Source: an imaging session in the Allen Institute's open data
# The motor cortex neuron that burst more after the mouse gave up

For twenty minutes, one neuron in a mouse's motor cortex controlled a water spout. The brighter the cell glowed, the faster the spout slid towards the mouth. The spout arrived on 104 of 106 trials, which looks like mastery. Yet the neuron produced only about two bursts of activity a minute while the mouse was drinking. Near the end the mouse lost interest and mostly left the spout untouched. The neuron then produced seven bursts a minute, about as many as before the task, and many of its neighbours became busier too.

The steps of the task showed more clearly in other cells. A small group climbed as the spout approached, two cells led the tongue by a third of a second, and one answered the delivery of water. Most of these cells belonged to groups that were already fluctuating together before the first trial. The session gives little evidence of a neuron being trained. It shows how a patch of cortex divides up the wait for a drink, and how that patch changes when the animal stops taking part.

## The circuit and the experiment

Layer 2/3 of motor cortex combines input from sensory cortex, thalamus and other frontal areas, and passes its output to the deeper neurons that project to the brainstem and spinal cord. Its excitatory pyramidal cells mostly fire sparsely, under the control of several kinds of inhibitory interneuron. A brain-computer interface tests how flexible this network is by making reward depend on one chosen cell, the conditioned neuron. In published work with this kind of task, mice raised that cell's activity within tens of trials, changed most other cells little, and moved the spout mainly with brief bursts (Daie and colleagues, 2026, bioRxiv preprint).

Here a two-photon microscope followed 35 hand-picked cells, 150 µm deep in primary motor cortex, at 58 frames a second. It read each cell through a small measuring window, which it shifted to follow movements of the brain. The fluorescence is taken to report calcium, an indirect measure of firing, and changes are given as a percentage of each cell's usual brightness. The mouse was a water-restricted, four-month-old female carrying the gene-editing enzyme Cas9. The records name no edited gene, indicator or labelled cell type.

After 104 seconds of rest, the trials began. A tone opened each one, and the spout had ten seconds to travel 7 mm. A lick after its arrival released water, and the spout stayed in reach until just before the next tone. The mouse licked ahead of the spout's arrival on the very first trial, so she probably knew the apparatus already. She collected water on all of the first 81 trials, a 15-minute stretch called the drinking phase below. She then faltered for ten trials, and on the last 15 she drank only twice. That final stretch is called quitting.

## Three groups of cells existed before the task began

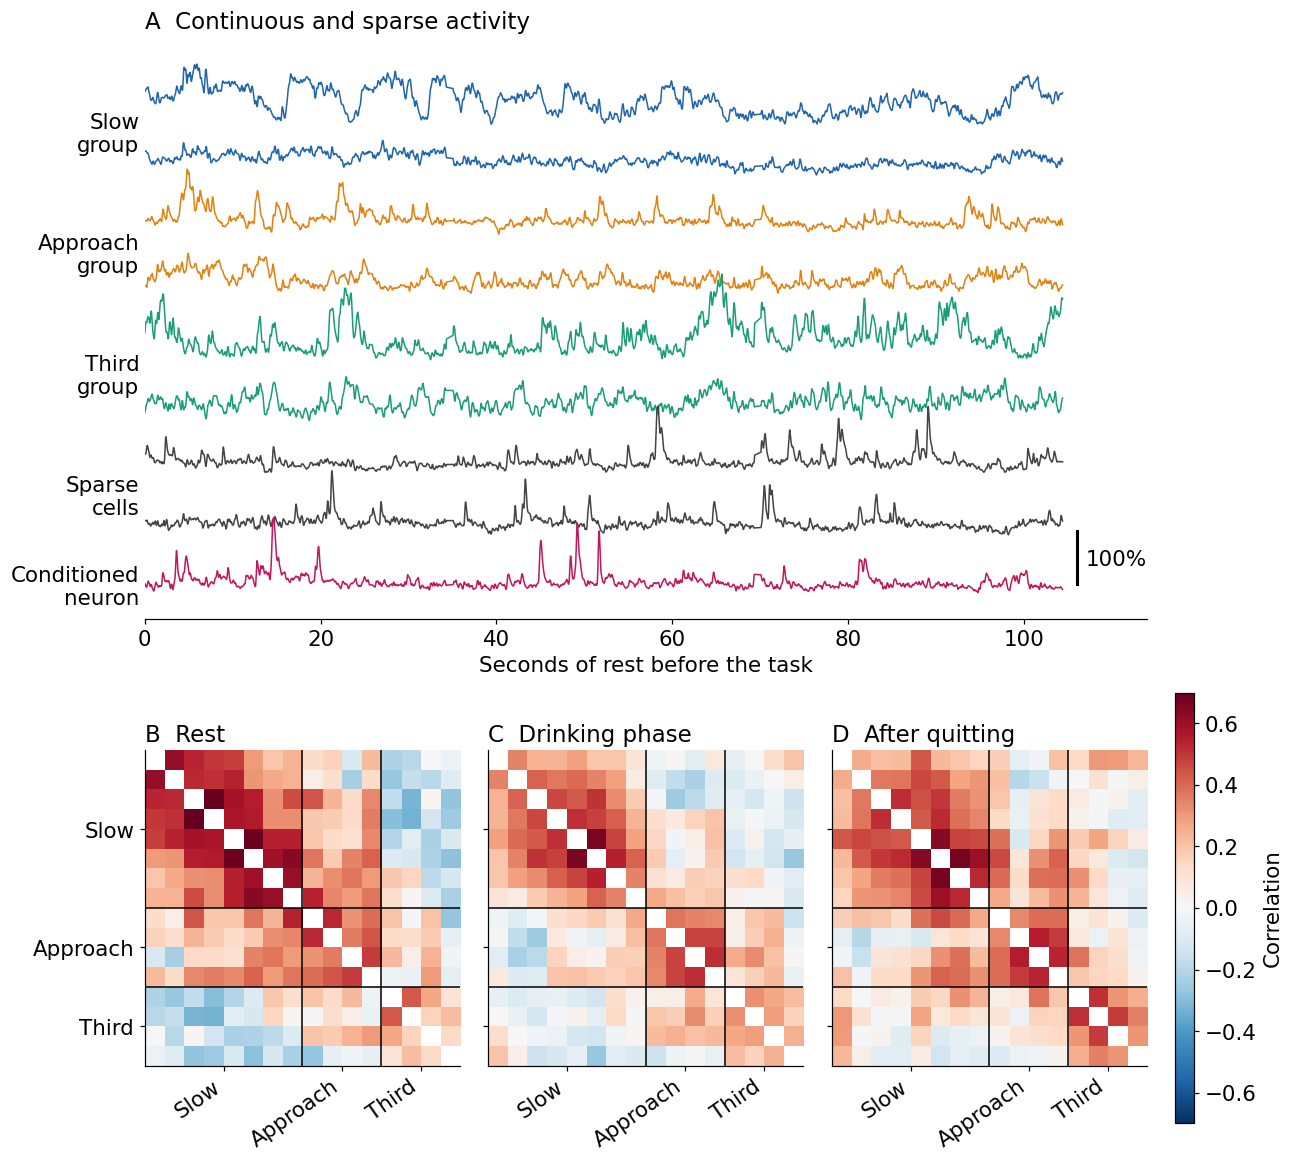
The cells ranged between two styles of activity. Nineteen, including the conditioned neuron, were sparse: they lay near baseline and occasionally produced a sharp calcium transient. A transient of at least 40% is called a burst here, although its spikes were not counted. The other 16 wandered more continuously up and down. The boundary between the styles is a convenience, and several cells, the conditioned neuron among them, sit near it.

During the drinking phase, away from licks, the continuous cells formed three groups. Eight drifted together over seconds (the slow group), with an average pairwise correlation of 0.35. Four made up the approach group, named for a response described below, with a correlation of 0.42. The remaining four formed a looser third group, at 0.25. Correlations between groups averaged only −0.04 to 0.12, and those among sparse cells 0.11.

The same groups were present at rest, with internal correlations of 0.47, 0.42 and 0.22. Across all 120 pairs of continuous cells, the pattern of coupling in the task matched the pattern at rest (r = 0.80) and after quitting (r = 0.83). Discounting brain movement and the background glow of surrounding fibres, both estimated from the sparse cells, left the approach and third groups intact. It weakened the slow group's correlation to 0.22, so part of that group's unity is a signal shared by the whole tissue.

This session's trials therefore recruited groups that already existed. Common input or mutual connections could hold each one together, and earlier training may have shaped them. Continuous activity is typical of interneurons and isolated bursts of pyramidal cells, so some groups may correspond to inhibitory cell classes. That is a guess from the shapes of the signals.

## Sparse cells burst more when the mouse quit

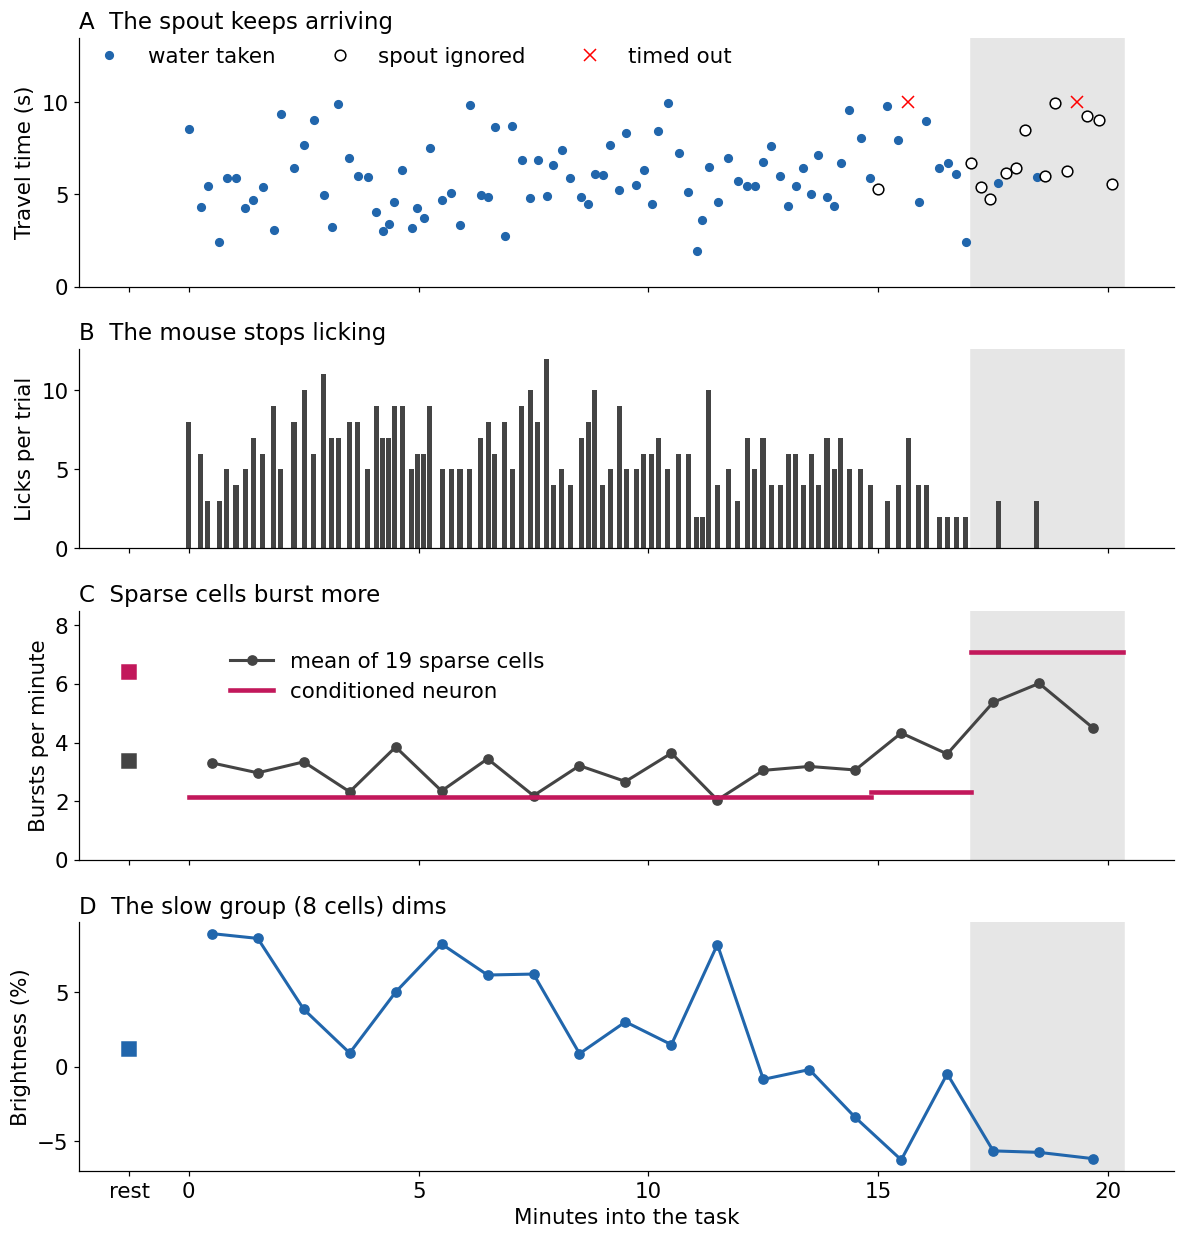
The mouse withdrew gradually. A rewarded bout typically contained seven licks in the first 40 trials, five in the next 41, and three thereafter. During the drinking phase her tongue reached the spout before it had finished moving on 89% of trials. Afterwards it never did on a rewarded trial. Satiety is the obvious explanation, though fatigue or drowsiness would look similar.

The sparse cells held steady through the drinking phase, averaging 3.2, 2.8 and 3.1 bursts a minute in successive five-minute periods. After quitting (grey in the figure) they averaged 5.2, about 1.7 times the earlier rate, with a 95% interval of roughly 1.3 to 2.1. Fourteen of the 19 increased. The rate was higher both during and between trials, and it exceeded the 3.4 bursts a minute seen at rest. Seconds in which at least four cells burst together rose from 3% to 12%. Both figures are about twice chance, so the cells became more active without becoming more tightly coordinated.

These rates exclude the time around licks. A drift in focus is unlikely to explain them entirely, because the ten sparse cells whose baseline stayed level or dimmed still rose from 3.3 to 4.9 bursts a minute.

The slow group went the other way, and started earlier. Seven of its eight cells dimmed, and the group was about 10 percentage points darker after quitting than during drinking, while the typical sparse cell's baseline did not change. More than half of the decline from its early level had happened by the last three minutes of the drinking phase, so it may reflect waning thirst or slow drift. One member, which at rest switched between high and low plateaus lasting seconds, fell by 31 points. Two cells of the third group followed yet another course. They were bright at rest, 14 to 19 points dimmer during drinking, and mostly recovered after quitting, which steady bleaching of the dye could not produce.

One possible mechanism is that an alert, thirsty state keeps certain interneurons active, and that their decline frees pyramidal cells to burst. Interneurons that express the peptide VIP, for example, are known to follow arousal (Szadai and colleagues, 2022, eLife), although they mainly inhibit other interneurons. Two results count against a direct link here. The slow group dimmed minutes before bursting rose, and within the drinking phase its ten-second fluctuations did not predict bursting at all (rank correlation 0.04). The two populations may respond separately to a wider change of state. The mouse also quit only once, so quitting cannot be fully separated from the passage of time.

## The conditioned neuron's bursts hardly mattered

The conditioned neuron burst 6.4 times a minute at rest, 2.1 times during the drinking phase and 7.1 times after quitting. The resting figure might be inflated if the cell was chosen for looking lively, but that would not explain the rebound.

The spout arrived anyway because the threshold for moving it lay 10% below the cell's usual brightness. The signal exceeded that threshold 76% of the time, so baseline glow pushed the spout steadily forward. Of the 104 successful trials, 73 contained no burst, and bursts supplied only about 9% of the total drive. With every burst replaced by baseline noise, the spout would still have arrived on 103 trials, with a median travel time of 6.2 seconds instead of 5.9. Quitting barely slowed it either: at the same interface setting, travel took 5.9 seconds while the mouse drank and 6.1 seconds afterwards.

Some changes look like learning. The interface was made harder twice during the drinking phase, cutting the spout's speed for a given brightness by 40%, and success held up. The cell's resting activity, played through the session's settings, would have succeeded on only about 78% of trials. Its brightness during the spout's travel rose by 4.5 points from the first to the last 20 drinking trials.

The measuring window can account for this gain. Early on it flipped between two positions about 4 µm apart, one of which made the cell look about 11 points brighter. It occupied the brighter position for about 15% of the rest period, 38% of the spout's travel in the first 20 trials, and 98% in the last 20 drinking trials. With the window in that position, the cell was no brighter late than early (a change of −1 point, standard error 1).

Reinforcement can only strengthen activity that makes a difference to the outcome. A burst saved this mouse about a second but almost never decided whether water came. That may be why her conditioned neuron never came to drive the spout with bursts as in the published experiments.

## Four cells climbed as the spout approached

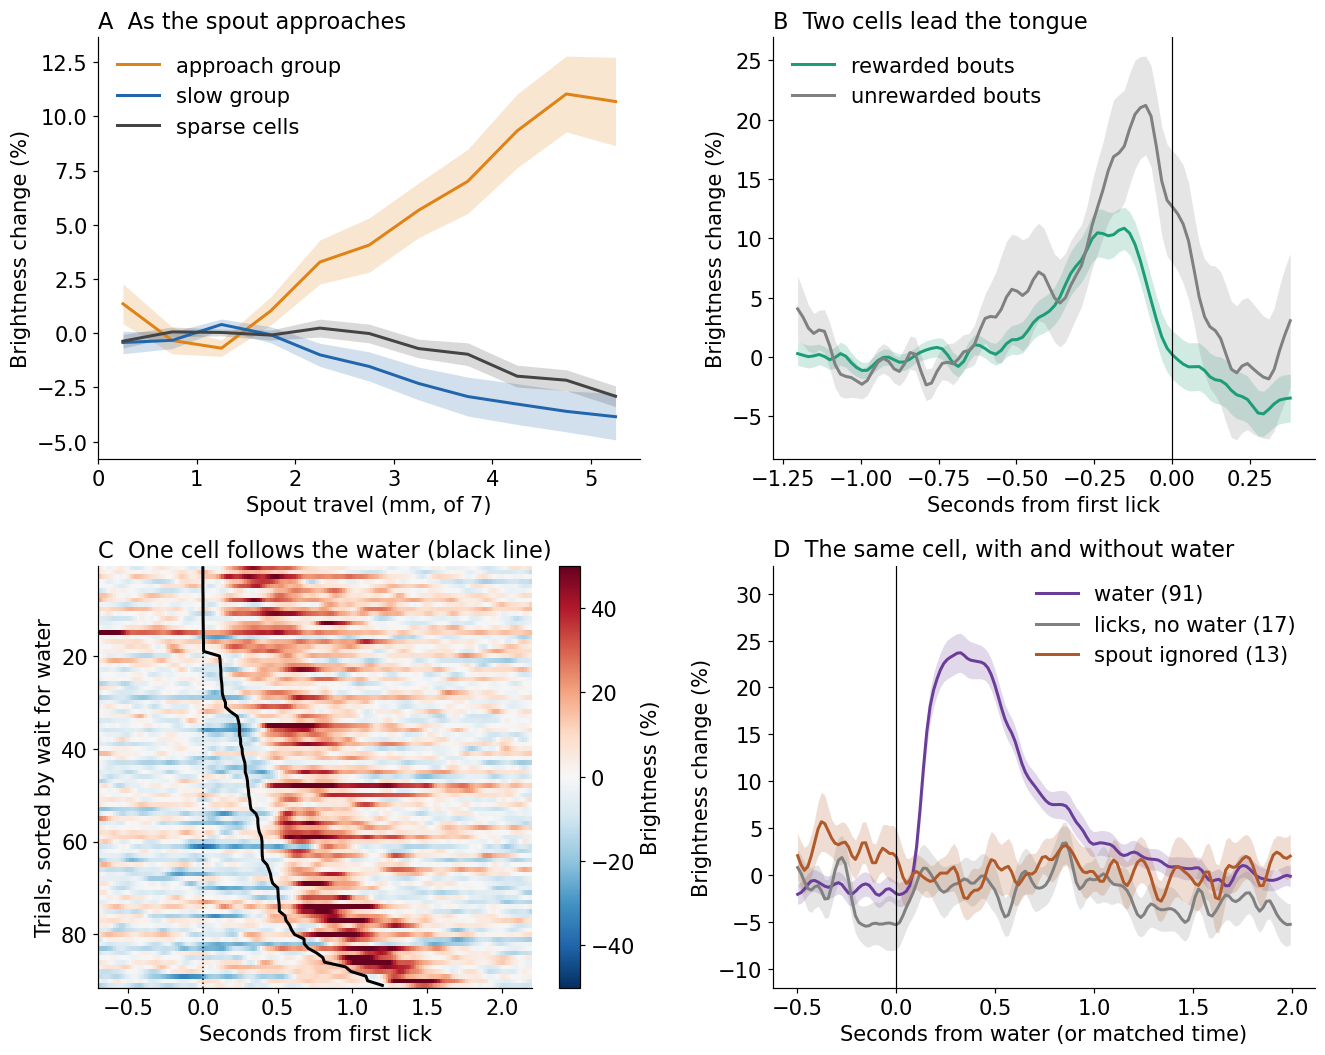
The approach group brightened by 9.0% (standard error 1.4) between the early part of the spout's journey and the stretch from 3.5 to 5.5 mm (panel A). It rose on 81% of drinking trials, by more than in any of 1,000 comparisons with the timing scrambled. The climb began at around 2 mm, long before the first lick, which typically came at 6.4 mm. The brain's position barely changed over this stretch, and the effect was the same after discounting movement and background. Only three of the 35 cells rose reliably on their own, and all three belonged to this group. The slow group dimmed by about 4%, mostly as part of a dip shared with the sparse cells, and the conditioned neuron showed no reliable climb.

Two members of the approach group were also the only cells to brighten reliably at the tone, by 6 to 7% within 0.4 seconds. Both had already risen by 4 to 7% as the spout withdrew in the preceding three-quarters of a second, so they may respond to the spout's movement as well as to the sound. They kept marking the start after the mouse lost interest, so news of each trial still reached this cortex.

Across all cells, the tendency to rise or fall during the approach was fairly stable between the two halves of the drinking phase (r = 0.71). Within the group, though, the load shifted. Three cells climbed more in the second half, one of them going from 2% to 13%. The fourth went from 17% to 10%, and then to 1% after quitting. The late trials were too few to show whether the group as a whole stopped climbing.

These cells could be preparing the lick, expecting water, or responding to whisker contact and postural adjustments as the spout nears. Elapsed time predicted their activity about as well as spout position did, so they cannot be said to measure distance. Each also varied greatly between trials: position or time accounted for only about 5% of its moment-to-moment variation.

## Two cells led the tongue

A much briefer signal appeared just before licking. It was clearest in the two third-group cells that had been dimmer throughout the drinking phase (panel B). They reached half their rise 0.38 and 0.31 seconds before the tongue first touched the spout. On rewarded bouts they peaked at 10% and 12%, between 0.24 and 0.14 seconds before contact, and were back near baseline as licking began.

Both rose about twice as much before the 17 bouts of licking that earned nothing, most of which were directed at a stationary spout between trials. Their signal therefore precedes licking whether or not water is due. It began ahead of the main lick-related movement of the brain, and that movement would have dimmed these cells or left them nearly unchanged.

The pair was not dedicated to licking, however. It produced about 18 transients of 15% or more each minute away from licks, and during the drinking phase only about one transient in seven was followed by a bout within half a second. It also brightened by about 18% at the 13 arrivals that the mouse ignored. These cells may follow movements of the face, or an impulse to move, that only sometimes ends with the tongue on the spout. The jaw and tongue start moving before contact, so the cells need not lead the muscles at all.

## One cell answered the water itself

The most precisely timed response belonged to a sparse cell. It reached half its rise 0.14 seconds after the water valve opened and peaked at 0.33 seconds. The response averaged 22% and exceeded 10% on 69 of the 91 rewards.

The mouse's habit of licking early separates the water from the movement. The wait from first lick to water varied from zero to 1.2 seconds, and the cell's response shifted with the water (panel C). It gave no response to licking that earned nothing, or to the 13 arrivals that the mouse ignored, averaging −1% in both cases (panel D). Brain movement had almost no effect on it. By contrast, a slow-group cell that peaked later, at 0.57 seconds, responded nearly as strongly to unrewarded licking (22% against 29%) and so seems to follow the act of licking.

The water response held up for most of the session: it was 23% over the first half of the rewards and 22% over the second. On the last ten rewards, taken as the mouse lost interest, it averaged about 13%, though these are too few to establish a decline. The cell could be reporting fluid on the tongue or the click of the valve, and thirst may also set the size of its response. Reward responses are known in several cell types of motor cortex, and in pyramidal cells they habituate over days of conditioning (Lee and colleagues, 2022, eLife). A cell like this one would be well placed to tell its neighbours when an action had paid off.

## Licking moved the brain, and the movement helped drive the spout

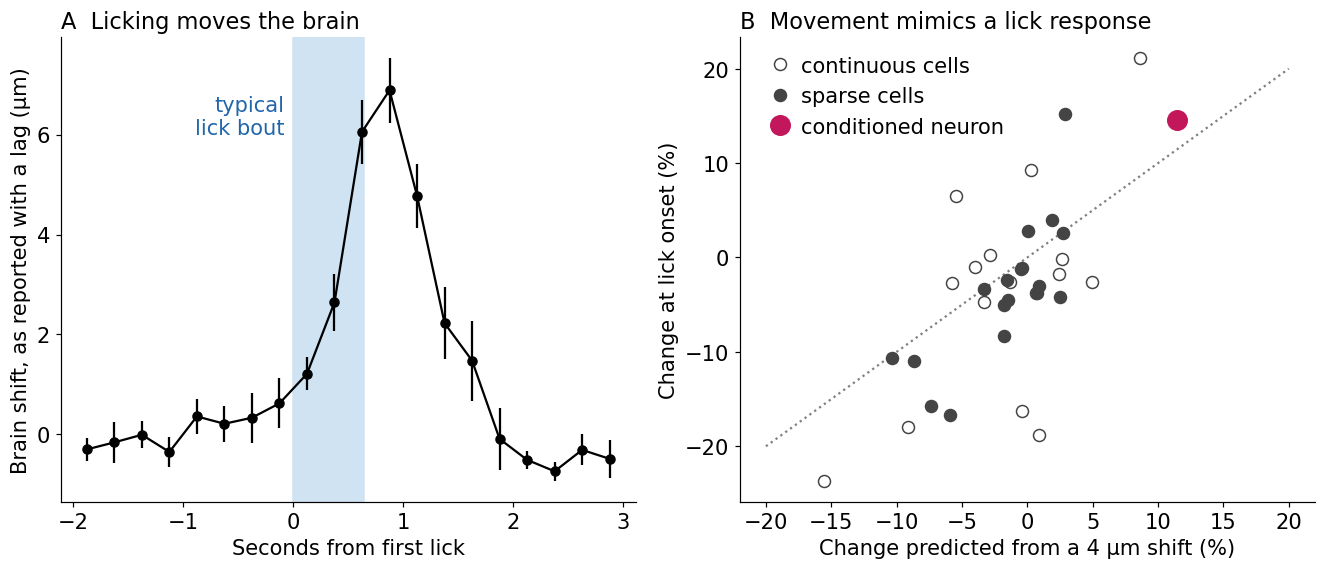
At the start of licking, 21 of the 35 cells changed brightness reliably, 8 upward and 13 downward. Much of this apparent motor code was mechanical. Each bout displaced the cortex sideways by about 4 µm on average, with a peak near 7 µm, probably through forces from the jaw and tongue. That is a sizeable fraction of a cell body. The microscope moved its measuring windows to follow, but only once a second and about half a second late.

Those shifts of the windows, when they happened far from any lick, reveal how each cell's brightness depends on position alone. This dependence predicted the apparent lick responses well (r = 0.70 across all cells and 0.84 among sparse cells). The late shift also created false responses after drinking. One cell's apparent 28% response a second after reward shrank to 10% or less on trials when its window stayed in place.

Of all 35 cells, the conditioned neuron gained the most from the displacement. It brightened by 15% at lick onset, and movement alone predicted about 11%. Its rise just before reward, which could easily pass for a learned command, was thus largely the brain shifting under the microscope. Because brightness set the spout's speed, early licking would have helped pull the spout through its last half millimetre. Nothing shows that the mouse exploited this deliberately.

## What the session adds up to

In this one mouse, a handful of layer 2/3 cells marked the stages of a trial in order: the start, the seconds of approach, the last third of a second before the tongue landed, and the water. The cells that ran ahead of the drink were mainly continuously active ones, in groups already present at rest. The sparse cells, including the one wired to the spout, changed most clearly on a slower scale, bursting more once the animal stopped drinking.

The cells were picked by hand, so their proportions do not describe the layer, and pupil size and body movements were not measured here. Whether the late bursting reflects a loss of inhibition remains open. Labelling the interneurons, and then restoring the mouse's motivation to see whether the bursts subside, would test it.

